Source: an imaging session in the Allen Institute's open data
# VIP cells that warm to a repeated picture

Most neurons in visual cortex respond best when a picture first appears and less as it repeats. The inhibitory VIP cells of this mouse mostly did the reverse. Nearly every one preferred some of eight photographs to others, and its activity grew over a few seconds as its favourite was flashed again and again. Swapping the picture erased the gain in little more than a second. The swap was the event that could earn the mouse water, yet a second later most of these cells were quieter.

Over longer times, excitement wore off instead. The first showing of a short film drove the cells harder than any other half minute of the session, and the second showing drew only a fifth of that response.

## The circuit and the experiment

VIP cells are interneurons named for the vasoactive intestinal peptide they make. Other work has shown that they mainly inhibit somatostatin interneurons, which inhibit the dendrites of excitatory pyramidal cells. Active VIP cells therefore tend to release the cortex from inhibition. Somatostatin cells inhibit them in return. VIP cells are known to be excited by running and suppressed by high-contrast patterns (Millman et al., 2020, eLife).

Experience changes their behaviour. In the task used here, novel pictures drive them, whereas familiar pictures suppress them and their activity climbs in the gaps between flashes (Garrett et al., 2020, eLife). This session falls between those states, because it was the mouse's second with this picture set. Six pictures, called "newer" below, had been seen in only one earlier session. Two "old" pictures were presumably carried over from training. That pairing comes from the general design of the Allen picture sets and is not marked in this session's records.

The mouse was a six-month-old female, head-fixed on a running wheel. Calcium signals were imaged about 11 times a second from 25 VIP cells lying 195 to 270 µm deep. Nine were in primary visual cortex (V1), and eleven and five were in the neighbouring lateromedial (LM) and anterolateral (AL) areas.

For an hour, a picture flashed for a quarter of a second every three quarters of a second, with grey between. After a series of typically twelve flashes it changed, and a prompt lick earned water. The picture changed 319 times, and 202 flashes were omitted. Five minutes of grey screen came before and after the task, followed by ten showings of a 30-second film.

The mouse ran for 83% of the task but hardly played. She licked in time for 22 of 95 changes in the first twenty minutes and for 2 of 219 thereafter. What follows is therefore mostly the cortex of an alert, running animal that was earning almost nothing.

Activity is given as fluorescence above a cell's quiet baseline, as a percentage of its usual brightness. Most of that brightness is background, so the percentages understate the true changes. Differences are in percentage points, and ± marks a standard error.

## Nearly every cell prefers some pictures

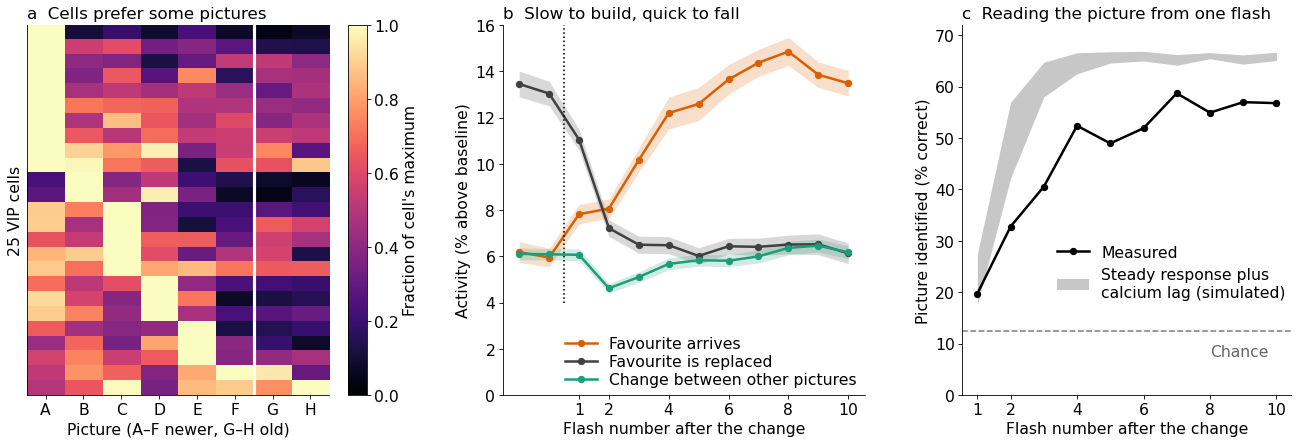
The sustained activity of 24 of the 25 cells depended on the picture on the screen (panel a). The count stayed the same after allowing for running, pupil size, licking and time in the session. Most preferences were broad. In the median cell, picture identity accounted for 15% of the variation from one series of flashes to the next. In the most selective cell, in V1, it accounted for 71%: that cell sat at 63% above baseline for one picture and between 3% and 14% for the other seven.

Preferences held across the hour, with a median correlation of 0.81 between the two halves. A cell's top picture, called its favourite here, often led only narrowly, and 14 cells kept the same one in both halves. Ten cells favoured picture A, yet the cells differed enough to be informative. The sustained activity of these 25 interneurons identified the picture in 75% of held-out series, where chance is 12.5%. Running, pupil size and eye position together did no better than chance.

These cells thus carry more than a general arousal signal. Each probably inherits a bias from the excitatory and somatostatin cells around it. If so, each picture would lift inhibition from a somewhat different part of the local network.

## Activity builds slowly and falls quickly

When a cell's favourite arrived, the first flash raised mean activity only from 6.1% to 7.8% (panel b, with favourites chosen on separate trials). Activity reached 12.2% on the fourth flash and peaked at 14.9% on the eighth, about five seconds in. Late flashes exceeded early ones in 23 of the 25 cells. The sluggishness of calcium stretches this rise but cannot explain all of it, because about half the cells were still below their starting level on the second flash.

The way down was shorter. By the second flash after the favourite was replaced, the cells had completed 88% of their fall. At the same moment after its arrival they had completed only 25% of their rise. Most of this asymmetry was not special to the favourite. Changes between other pictures also pulled activity down on the second flash (green line), and such a dip both delays a rise and hastens a fall. Measured against those changes, the fall was 66% complete and the rise 44%. When the mouse was running and not licking, that gap shrank to an unreliable 61% against 55%.

One flash's worth of activity identified the picture 20% of the time on the first flash, 52% on the fourth and about 57% from the seventh onward (panel c). Much of this climb would appear even if the cells responded identically to every flash, because calcium takes time to build and to clear (grey band). Only the slower approach of the measured curve hints that the signal itself sharpens.

There is a precedent for slow growth. During a sustained high-contrast stimulus, VIP cells in V1 grow more active while most somatostatin cells fade (Heintz et al., 2022, Nature Communications). This session shows growth that depends on the picture and survives half-second blanks. A plausible mechanism is that the somatostatin cells driven by one picture adapt as it repeats, gradually uncovering the VIP cell's excitation. A different picture would recruit fresh inhibition at once. No somatostatin cells were recorded, so this remains a hypothesis.

## A change of picture quiets most cells

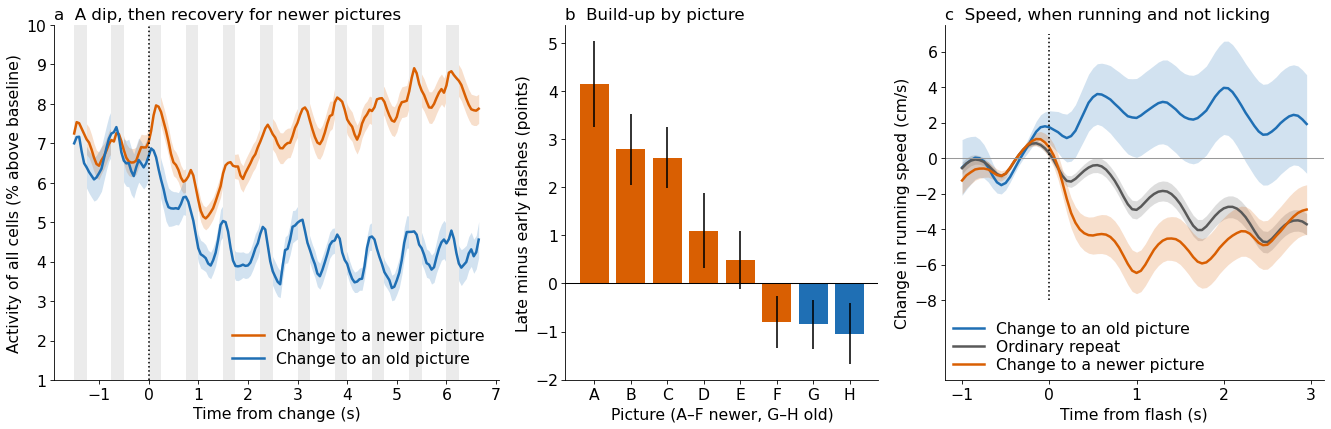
The dip after a change showed as a trough in the whole population (panel a; grey bars mark flashes). About a second after the swap, 16 cells were reliably suppressed and only one, in LM, was excited. Mean activity fell by 1.6 ± 0.2 points from a level of 7.1%, a loss of nearly a quarter. Cells lost about the same fraction whether the change was between their better pictures or their weaker ones. Ordinary repeats produced no fall.

A brief excitation could come first. The first flash of a newer picture lifted the population by 0.8 points within about a third of a second, reliably so in six cells. The first flash of an old picture lowered it by 0.5 points.

The mouse often slowed at a change, and slowing alone lowers VIP activity. Allowing for running, pupil size and licking reduced the trough to 1.0 point. It was still 1.4 ± 0.4 points deep on trials when she held her speed and did not lick.

Water did not reverse it. Activity fell by 4.5 points after the 24 rewarded changes, when she braked hard to drink, and by 2.5 after missed ones early in the task. Running and licking accounted for the difference. Only one cell, in AL, rose promptly after reward. This contrasts with the cortex-wide recruitment of VIP cells by reward in mice first learning an auditory task (Szadai et al., 2022, eLife). A long-familiar reward in a poorly motivated animal may simply be a weak event. The trough itself would fit the fresh inhibition proposed above.

## Activity recovers for most of the newer pictures

After a change to a newer picture, the population climbed out of the trough. After a change to an old one, it stayed down. Over the sixth to tenth flashes, activity averaged 8.1% for newer pictures and 4.3% for old ones, and 22 of the 25 cells differed in that direction. No cell clearly preferred an old picture, although in two cells an old one about matched the best.

The build-up, meaning those late flashes minus the first two, was 1.8 ± 0.3 points for newer pictures and −0.9 ± 0.4 for old ones. Fourteen cells built up reliably for newer pictures and none for old. The build-up was similar in V1, LM and AL, at 1.9, 1.6 and 2.1 points. Allowing for running, pupil size and licking left it at 1.5.

The mouse distinguished the two groups as well (panel c). When she was already running and did not lick, she slowed by 5.2 ± 1.1 cm/s after a change to a newer picture. After a change to an old one, she sped up by an uncertain 2.9 ± 2.0 cm/s. Runs tend to end anyway, and she lost 2.4 ± 0.5 cm/s after ordinary repeats, so only about half of the slowing belongs to the change. Even so, some of the changes she missed seem to have registered.

It is tempting to conclude that the slow build-up is what remains of a novelty response in the second session, and that long training removes it. One result argues for caution. Picture F was newer and slowed the mouse like the others, yet the cells treated it like an old one (panel b). With only eight pictures, a randomly chosen pair would fall among the lowest three 11% of the time. Contrast or content could therefore explain what looks like memory.

## A missing flash adds a signal that largely ignores the picture

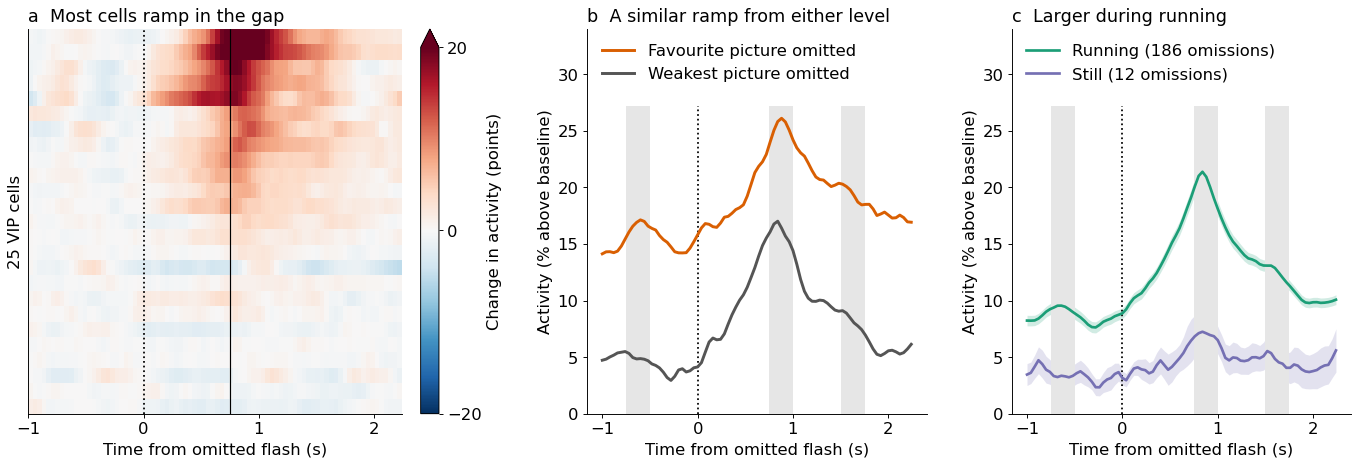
The familiar-picture pattern was already present in this second session. Nineteen cells followed the flash rhythm, and twelve of them peaked within about a tenth of a second of flash onset, having climbed during the preceding grey. The other seven peaked 0.2 to 0.45 seconds after onset, as cells excited by the picture would.

When a flash was omitted, 16 cells ramped upward: six in V1, seven in LM and three in AL (panel a). They gained 9.1 ± 0.5 points, averaged over the half second around the top of the ramp. The ramp peaked 0.85 seconds after the missing flash was due, just after the next picture appeared, and halved within a further 0.45 seconds. The surrounding tissue brightened by only about one point. The cells that ramped most were also those most suppressed by a change, with a rank correlation of 0.75.

Although these cells had favourites, the ramp said little about which picture was missing. Its size depended on the picture in only 2 of the 16 cells, and it identified the picture just 18% of the time. Cells rose by 8 points when their favourite was omitted and by 10 when their weakest picture was, starting from very different levels (panel b). A selective, sustained signal and an unselective ramp thus seem to add within the same cells.

The ramp need not signal a violated prediction. It was no larger after many repeats than after a few. Near the end of the task it carried the cells to about the level they held while the mouse ran during the steady grey screen that followed. The simplest account is that flashes hold these cells down and a longer gap lets them recover. Electrical recordings in this task likewise found that firing in visual cortex ramps straight through an omission without marking it (Nitzan and Buzsáki, 2025, Science Advances).

## Running raises activity, but slowly

During the task, mean activity was 8.0% when the mouse ran and 3.5% when she stood still, although the images were less reliably aligned during stillness. Eighteen cells were more active during running and two were less so. The omission ramp was 9.7 points during running and 2.9 during stillness (panel c), but only twelve omissions found her still, mostly late in the hour. Running may supply the drive that the gap uncovers.

During the final grey screen she fell into a rhythm of sprints and halts, about one every ten seconds. Across 24 sprints, her pupil peaked 0.8 seconds after she set off and her speed at 1.6 seconds. The VIP population did not peak until 5.1 seconds. Its activity was 5.7% while she ran at 66 cm/s, then 10.2% when her average speed had dropped to 45 cm/s. This late rise appeared in 22 of the 24 sprints and came mainly from six cells spread over all three areas. Activity stayed high for as long as she kept running, then fell from about 12% to 4% within a second of a halt. Runs during the task brought a smaller rise that peaked at 4.4 seconds.

These cells were therefore not simply reporting current speed. A slowly building excitation, perhaps from acetylcholine, could produce the lag. Because running and pictures both gave a slow rise and a quick fall, part of that pattern may belong to the cells themselves or to their calcium signal.

## Beginnings excite the cells, and the excitement wears off

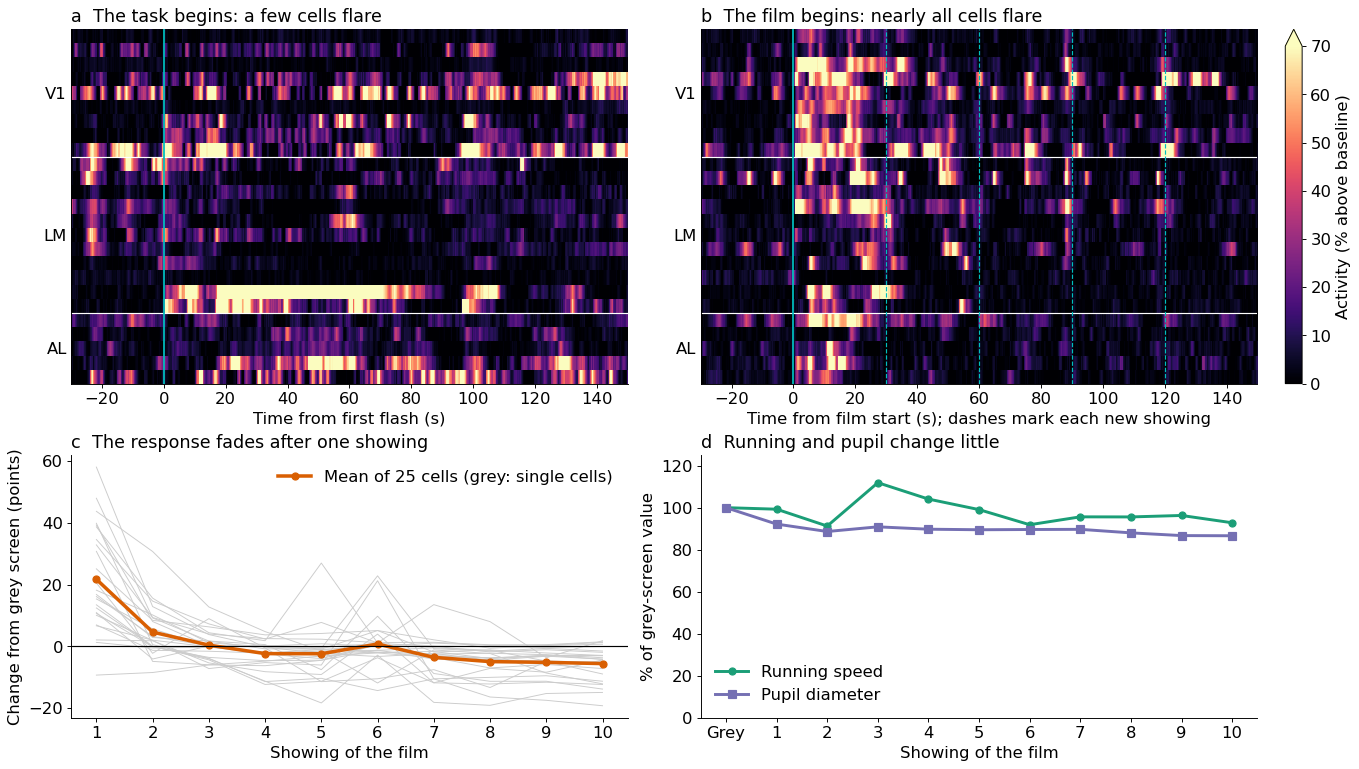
When the film first played, 24 of the 25 cells rose above their grey-screen level (panel b; each row is a cell). The mean increase was 21.8 points. It shrank to 4.7 on the second showing and 0.4 on the third, and by the last four showings most cells sat below their grey-screen level (panel c). For 22 cells the first showing was the strongest of the ten. The fade began within that showing, from about 25 points in its first half to 13 in its last five seconds. It may therefore reflect time since the film began rather than recognition of a repeat.

The mouse averaged 33, 30 and 37 cm/s during the first three showings, and her pupil varied by about 3% (panel d). Her sprints tended to recur at the same two points in the film, but the first-showing response was large whether she was running or still. It appeared at every imaged site, while stray light from the screen persisted through all ten showings. She had probably seen this film at the end of earlier sessions, so the cells may have been responding to its newness that day, or to the abrupt end of the grey.

The film also reached cells that the task had barely touched. Two cells ignored the flash rhythm and the omissions, showed no trough at changes, and had only faint picture preferences. They rose by 33 and 18 points during the first showing. No cell in this sample was unresponsive to everything.

Nor had the cells lost the ability to respond afterwards. Once, as she broke into a sprint during the sixth showing, nine of the eleven LM cells surged together by more than 40 points, while only one of the fourteen cells elsewhere did. This single event suggests that VIP cells can be recruited in one area largely on their own.

The start of the task recruited a narrower group (panel a). Three cells in the deeper planes, one in V1 and two in LM, were roughly eight to ten times as active in the first two minutes as later. None of them ramped during omissions. Free water was given in those minutes, but later rewards did not revive the flare.

Over the hour, the build-up to newer pictures declined from 2.8 to 1.6 to 1.1 points in successive twenty-minute periods, each uncertain by about 0.5. Allowing for running, pupil size and licking made the decline smaller and uncertain. The median cell also lost about 40% of its resting fluorescence above background. However, the omission ramp held at 8.7, 10.6 and 8.0 points, which argues against dimming alone. Growing familiarity is one candidate and the mouse's waning interest is another. A guess that would cover the film and the task alike is that an excitatory input signalling recent novelty habituates, while the inhibition delivered by each flash persists.

## What this session can and cannot say

In this one mouse, VIP activity had separable parts: a level raised by running, an unselective ramp whenever the screen stayed grey, a dip after a change of picture, and a picture-specific component that emerged as the dip passed. If these cells disinhibit their neighbours as they do in other experiments, that release weakened a second after a change and grew once a fairly new picture had been repeating for a while. It might help sustain the processing of such a picture as excitatory responses adapt.

That function is conjecture, because the targets of these cells were not recorded. The sample is small and dim, the start of the task and of the film each happened once, and calcium follows spiking only indirectly. The build-up and the trough are clear in sustained fluorescence but were not reliable when only sharp calcium events were counted, so their size in spikes is unknown.

